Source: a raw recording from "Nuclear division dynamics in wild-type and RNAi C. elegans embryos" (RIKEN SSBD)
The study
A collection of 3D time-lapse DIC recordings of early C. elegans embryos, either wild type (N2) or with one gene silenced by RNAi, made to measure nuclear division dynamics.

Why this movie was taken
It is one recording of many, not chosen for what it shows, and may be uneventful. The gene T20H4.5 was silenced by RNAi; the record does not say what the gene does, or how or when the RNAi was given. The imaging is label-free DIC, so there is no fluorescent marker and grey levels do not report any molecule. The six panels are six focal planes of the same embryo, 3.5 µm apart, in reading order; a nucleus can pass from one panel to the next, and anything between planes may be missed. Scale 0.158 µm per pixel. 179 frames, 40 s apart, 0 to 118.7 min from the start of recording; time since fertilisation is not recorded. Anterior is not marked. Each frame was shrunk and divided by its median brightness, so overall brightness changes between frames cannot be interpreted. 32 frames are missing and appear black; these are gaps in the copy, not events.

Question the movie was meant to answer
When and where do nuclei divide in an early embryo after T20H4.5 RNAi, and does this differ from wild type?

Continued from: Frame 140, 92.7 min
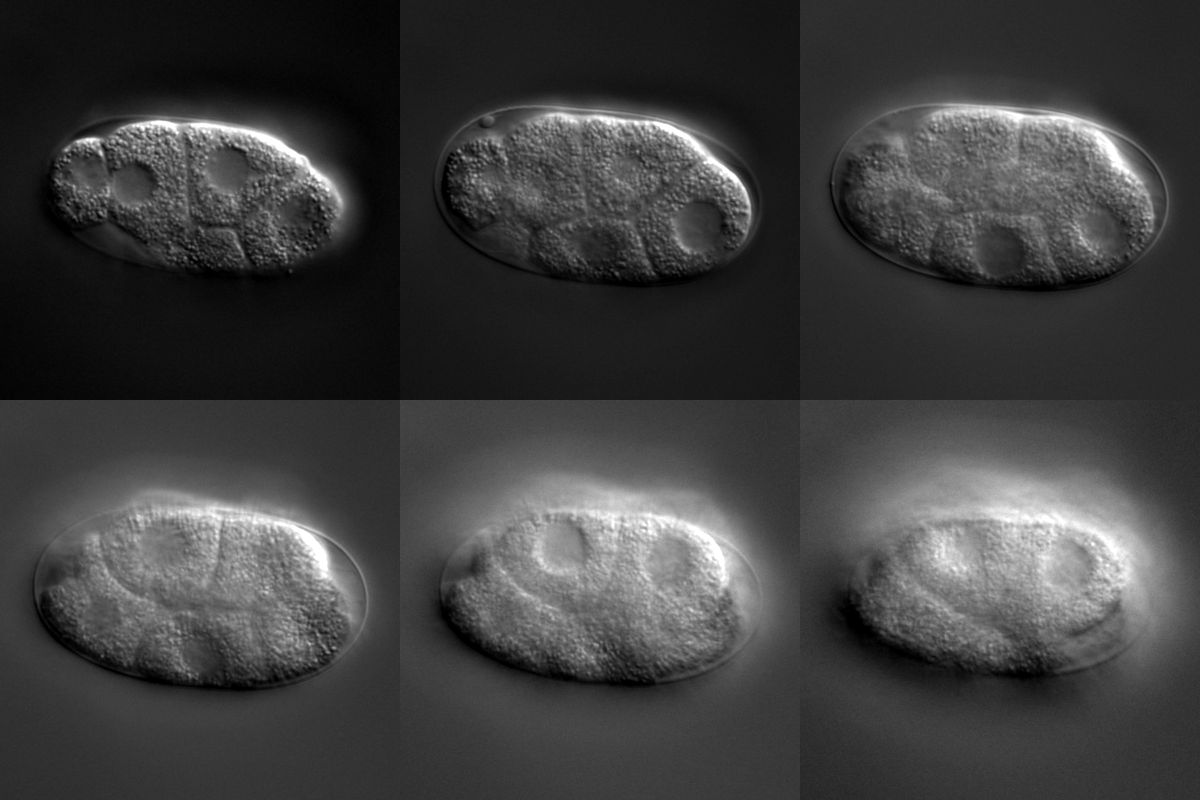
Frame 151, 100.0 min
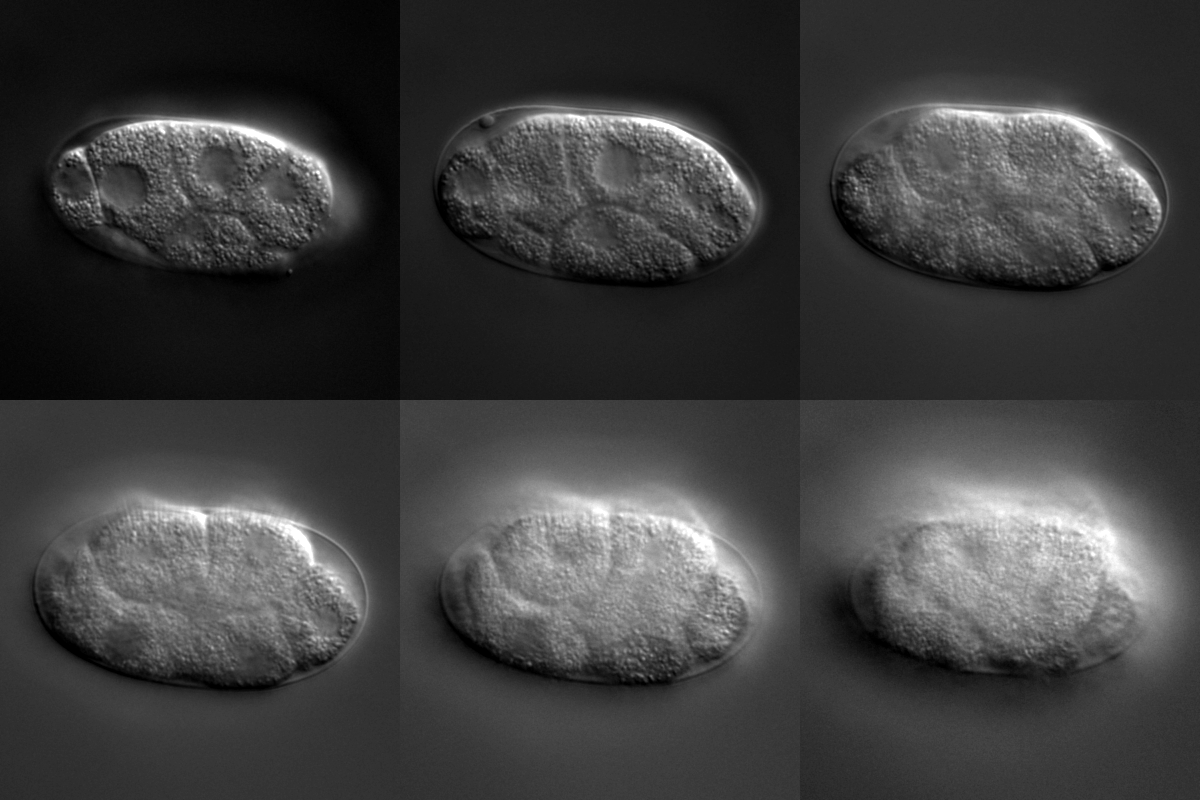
The four AB granddaughters have entered mitosis almost together, while MS, E and P3 keep round interphase-like nuclei, preserving the wild-type order. By 96.0 min the deep anterior AB nucleus is nearly lost and its shallow counterpart has shrunk and blurred. The two presumptive ABp daughters follow over the next few minutes, the deeper one fading last. Such closely timed losses suggest nuclear envelope breakdown under a shared AB-lineage clock, though movement between planes may contribute.

The shallow ABp daughter has rounded into a dome against MS and E, probably through rising mitotic cortical tension. The shallow ABa daughter appears furthest along. By 100.0 min it has separate granule-poor areas in shallow and mid-depth planes, and a distinct lobe reaches deeper at the anterior pole. This suggests anaphase elongation through depth, but no completed furrow is visible.

Breakdown comes nearly 30 min after ABa's furrow. In wild-type embryos of this collection the same cells have already cleaved by 14–16 min, so the third AB cycle is slower still than the first two.

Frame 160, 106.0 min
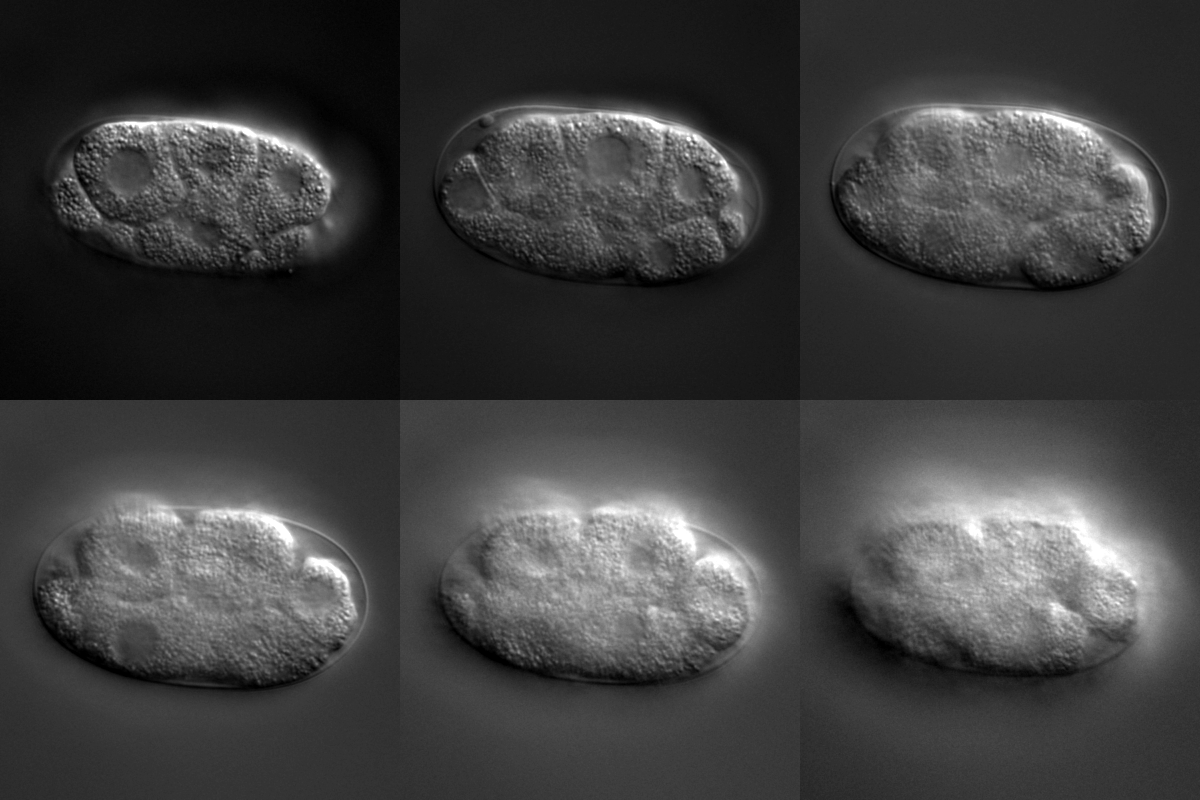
The AB lineage has passed through cytokinesis, probably giving eight AB cells and a roughly twelve-cell embryo, although not every pair can be followed between planes. By 102.7 min new indentations surround a compact, rounded cell at the anterior pole and cut off another on the flank where the shallow ABp daughter had domed. That dome has gone, replaced by smaller cells around MS and E. The flank notch sharpens by 104.0, and small granule-poor nuclei are visible in several AB cells by 105–106 min, suggesting near-synchronous mitotic exit.

MS and E remain in interphase or early prophase. E's nucleus is now large and round in the shallowest plane, where E has spread over P3. P3 and the MS nucleus now show best one plane deeper, probably displaced as neighbours divided and repacked.

AB-before-MS/E order is wild-type. These furrows began in a recording gap, 33–36 min after ABa's, against about 25 min for the previous cycle. In the collection's wild-type embryos this cycle takes 14–16 min, hardly longer than the one before, so normal lengthening cannot explain the delay. One embryo still cannot tie it to RNAi alone.

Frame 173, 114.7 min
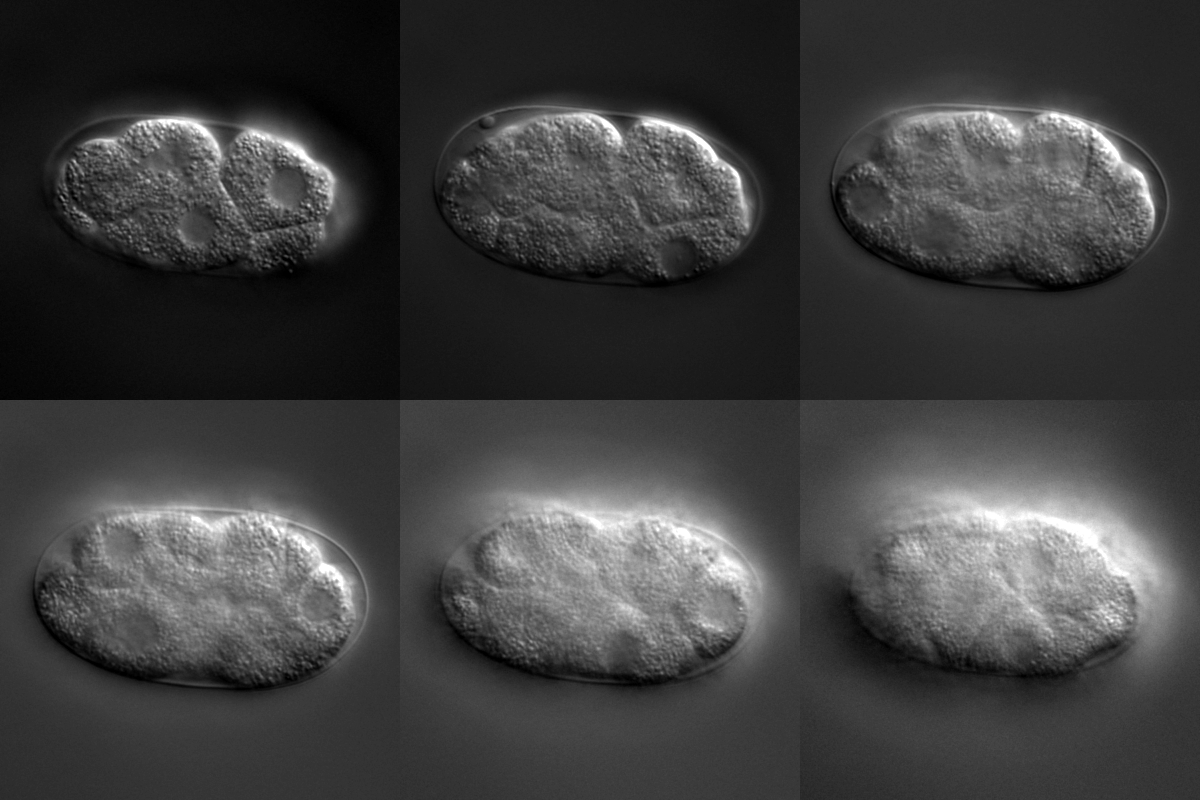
MS has passed from prophase into cytokinesis, and E has entered mitosis just behind it. MS's large nucleus loses its edge by about 110.7 min and is gone by 112.0; E's fades from the shallowest plane by 112.0, leaving a ragged oval clear zone one plane deeper. This suggests envelope breakdown in both, MS slightly first. From 114.0 min a deep notch, seen in three planes, cuts into the middle of MS's former outer surface, probably the furrow separating MSa and MSp along the long axis. A shallower dent lies over the middle of E, posterior to where the E–MS contact was, so it is probably E's own furrow beginning. Neither ring is shown to have closed.

The AB daughters visible have larger, crisper nuclei, as expected in interphase, and C and P3 keep round nuclei. The sequence AB, then MS and E, with C and P3 later, is wild-type. MS is cleaving about 38 min after EMS's furrow, roughly double the 17–18 min in three wild-type embryos of this collection, so slow cycling extends to the EMS lineage.

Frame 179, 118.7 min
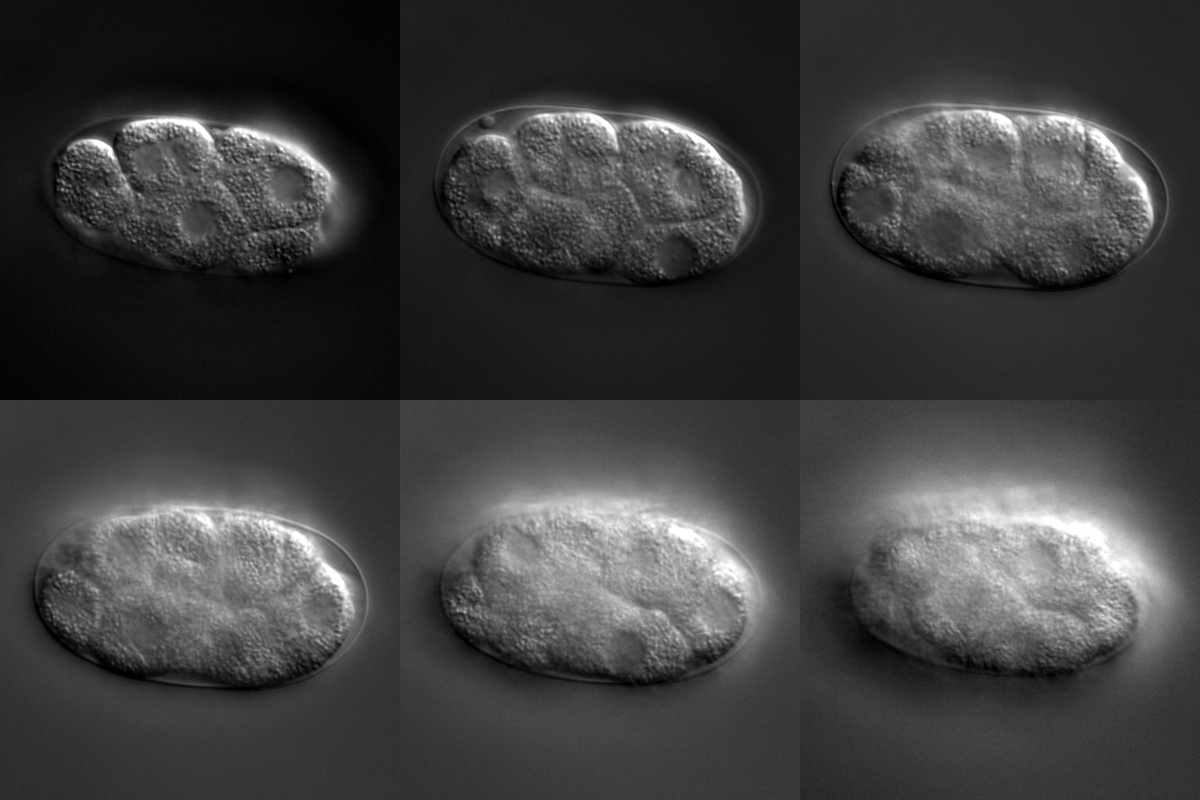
The presumed E cell now appears to complete its cleavage just behind MS, and the recording ends with the endomesoderm in mitotic exit. The shallow dent near the posterior end deepens from 116.0 min, and by 118.0 a boundary crosses the shallowest plane and cuts off a rounded posterior cell. That cell and its anterior neighbour both gain clear, granule-poor centres, probably re-forming nuclei, as expected of sisters (Ep and Ea).

The deep notch assigned to MS has narrowed into a straight contact at mid-depth, flanked by clear zones. This fits MSp and MSa spreading together as tension falls. Neither notch is likely to be the E–MS contact: that contact lay between them before division, and the lobe between the notches now shows two clear centres, probably Ea and MSp.

The visible AB nuclei remain round, and C and P3 show no furrow. The order and layout therefore look wild-type to the end. E's furrow came nearly 40 min after EMS's, in keeping with the doubled MS cycle. The cycles are consistently slow against the wild-type recordings, but with temperature unrecorded this embryo alone cannot attribute that to T20H4.5 loss.

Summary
The early embryo runs on maternal supplies, dividing without growth; inherited polarity makes its daughters unequal in size and division timing. At 0.0 min the pronuclei had met posteriorly during pseudocleavage, which relaxed by about 6–9 min as the pair centred. The zygote furrowed from about 17 min into larger AB and smaller P1. AB began cleaving at 42.0 min with a depth-tilted spindle, and P1 followed by 47.3, giving a rhomboid four-cell embryo. ABa furrowed at about 67 min, ABp at about 70, EMS at 75–77 and P2 at about 85. The AB granddaughters divided nearly together around 101–102 min; presumed MS and E followed at about 114–118.

Between divisions, nuclei re-formed and grew while cells flattened against one another, probably as mitotic cortical tension fell and adhesion drew them together. The embryo ended at roughly 14 cells, although not all were followed. Lineage names rest on position, size and order.

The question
Division order and geometry look wild-type, but timing does not. Successive AB-lineage furrows came about 25, 25 and 33–36 min apart. In four wild-type embryos of the same collection they came 13–14, 14–15 and 14–16 min apart. EMS-to-MS took about 38 min against 17–18 in three of them, and P1 lagged AB by 4–6 min against 2–3. A second T20H4.5 RNAi embryo was also slow, at about 21, 21 and 24 min. So cycles are roughly 1.8 times wild-type length early, and more than double later. The recordings come from different days, with no temperature and no proof of silencing, so T20H4.5 loss is a likely but unproven cause. Nuclear positions are coarse because of plane spacing, missing frames and unresolved chromosomes.

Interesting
1. Slowing spans the AB and P1 lineages, preserves order and worsens with each cycle. A shared limit fits: the gene encodes the complex I subunit NDUFS8, whose RNAi lowers complex I-dependent respiration in adult worms [PMC2719872], so reduced energy supply is one guess and cool conditions another. Confidence is high for slow cycles, low for cause. Test: temperature-matched controls recorded the same day, ATP or respiration measurements, and histone/tubulin markers to locate the slow phase.

2. The anterior cortex withdrew from the eggshell by 6–9 min, leaving a gap that persisted through the two-cell stage, and bulged there during later divisions (73–83 min). Wild-type embryos also show an anterior gap, conspicuous in two of the recordings, so the withdrawal is not evidence of an RNAi effect. Test: myosin and membrane markers, comparing gap size across embryos.

3. A small round body, about 2.5 µm across, lies against the eggshell near the presumed posterior end. It is already visible by 12.7 min, before any cleavage, so it is not a fragment shed by a dividing blastomere. A polar body is likely, yet one lies at the AB end in a wild-type recording. Cell sizes and division order still support the axis assigned here. Perhaps the sperm set the posterior on the polar-body side, or the body was displaced. Confidence in its identity is low. Test: a histone marker, with PAR-2 or P-granule markers for the axis.

